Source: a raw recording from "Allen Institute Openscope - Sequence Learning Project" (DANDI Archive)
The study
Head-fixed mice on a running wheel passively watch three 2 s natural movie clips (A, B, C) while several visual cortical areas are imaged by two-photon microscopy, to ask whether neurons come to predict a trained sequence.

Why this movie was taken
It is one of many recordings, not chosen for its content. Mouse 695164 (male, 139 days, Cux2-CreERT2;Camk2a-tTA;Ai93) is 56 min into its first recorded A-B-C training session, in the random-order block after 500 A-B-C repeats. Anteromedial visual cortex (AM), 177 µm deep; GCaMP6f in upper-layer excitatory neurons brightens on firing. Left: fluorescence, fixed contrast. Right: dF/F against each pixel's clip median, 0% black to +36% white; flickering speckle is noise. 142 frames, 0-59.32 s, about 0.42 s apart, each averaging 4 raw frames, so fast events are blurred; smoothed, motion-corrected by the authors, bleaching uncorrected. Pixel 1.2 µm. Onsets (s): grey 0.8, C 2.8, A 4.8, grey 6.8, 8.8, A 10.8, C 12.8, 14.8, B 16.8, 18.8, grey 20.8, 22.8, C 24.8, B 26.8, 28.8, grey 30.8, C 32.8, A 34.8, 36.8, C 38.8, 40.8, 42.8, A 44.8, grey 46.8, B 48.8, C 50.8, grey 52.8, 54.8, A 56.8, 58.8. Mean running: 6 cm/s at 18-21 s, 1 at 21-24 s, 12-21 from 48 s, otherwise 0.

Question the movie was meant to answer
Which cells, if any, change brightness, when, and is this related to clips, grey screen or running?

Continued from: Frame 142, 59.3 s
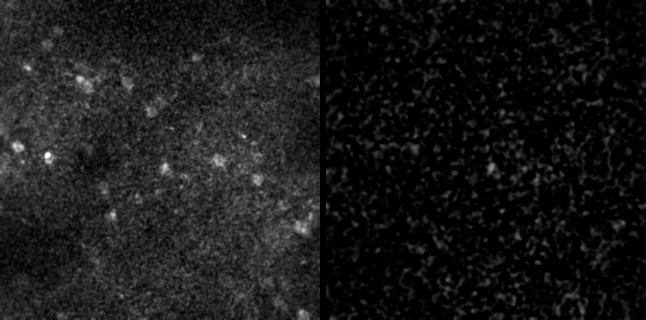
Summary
Layer 2/3 excitatory neurons in AM combine visual input with signals about behavioural state. When they spike, calcium entry brightens GCaMP6f, and the signal fades as calcium is cleared. Activity stayed sparse, passing between single cells while most resting somata remained at baseline.

A neuron at the field edge fired strongly during clip A (5.9-6.7 s), with several dendrites lit, and was still clearing calcium at 10.1 s. A third cell, cut off by the opposite edge, rose in all six complete A clips (peaks 5.9, 12.2, 35.3, 38.3, 45.9, 57.6 s). A second neuron fired at clip onsets (10.9, 18.9, 29.0 s, weakly 57.2 s). One compact body burst six times (from 20.6, 28.2, 34.5, 40.8, 48.0, 52.2 s). A corner soma fired at 20.2-21.9 and 52.2-52.6 s. Dendrites at one edge lit up at 2.9, 13.0 and 25.2 s. Other somata flashed once or twice. The tissue stayed in place and in focus throughout, including during running.

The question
Partly answered, and for one cell yes. The third cell followed clip A: its six responses were larger than in any of the 23 other presentations (B, C or grey), a ranking expected by chance once in about 475,000 shuffles for one chosen cell and about once in 80 after searching the whole field. It responded after C, grey and A, so it needed no particular predecessor, and its size varied about fourfold. In a recording of the same field four days later, the matching cell again brightened strongly only during A. Edge dendrites lit early in three of nine C clips and in no other clip, and the second neuron's bursts clustered at onsets; both are suggestive only. The first edge neuron, compact body and remaining cells showed no reliable link. Grey evoked no consistent response, and sustained running did not activate the population. Few repeats prevent excluding weak tuning or an effect of sequence.

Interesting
1. The third cell's A response came mostly about 1 s or more after onset, with variable size. It probably responds to a feature inside the clip. Selectivity for A is fairly secure; the feature is unknown. Playing A in segments, with eye tracking, would find it.

2. Dendrites at one edge lit up without a visible soma at 2.9, 13.0 and 25.2 s, 0.1 to 0.4 s into C. One neuron outside the field could respond early to C after a different stimulus, but chance remains possible, and it missed the C at 32.8 s. Confidence is low for C tuning, moderate for dendritic calcium. Imaging a wider volume over many C repeats would test this.

3. The compact body was silent for 20 s, then burst every 5 to 8 s, beginning in A, B, C and grey, while neighbours stayed quiet. It could be unusually excitable, or carry a state signal such as arousal. Recurrence is secure, its meaning is not. Long recordings with pupil tracking, in darkness and during clips, could distinguish these.

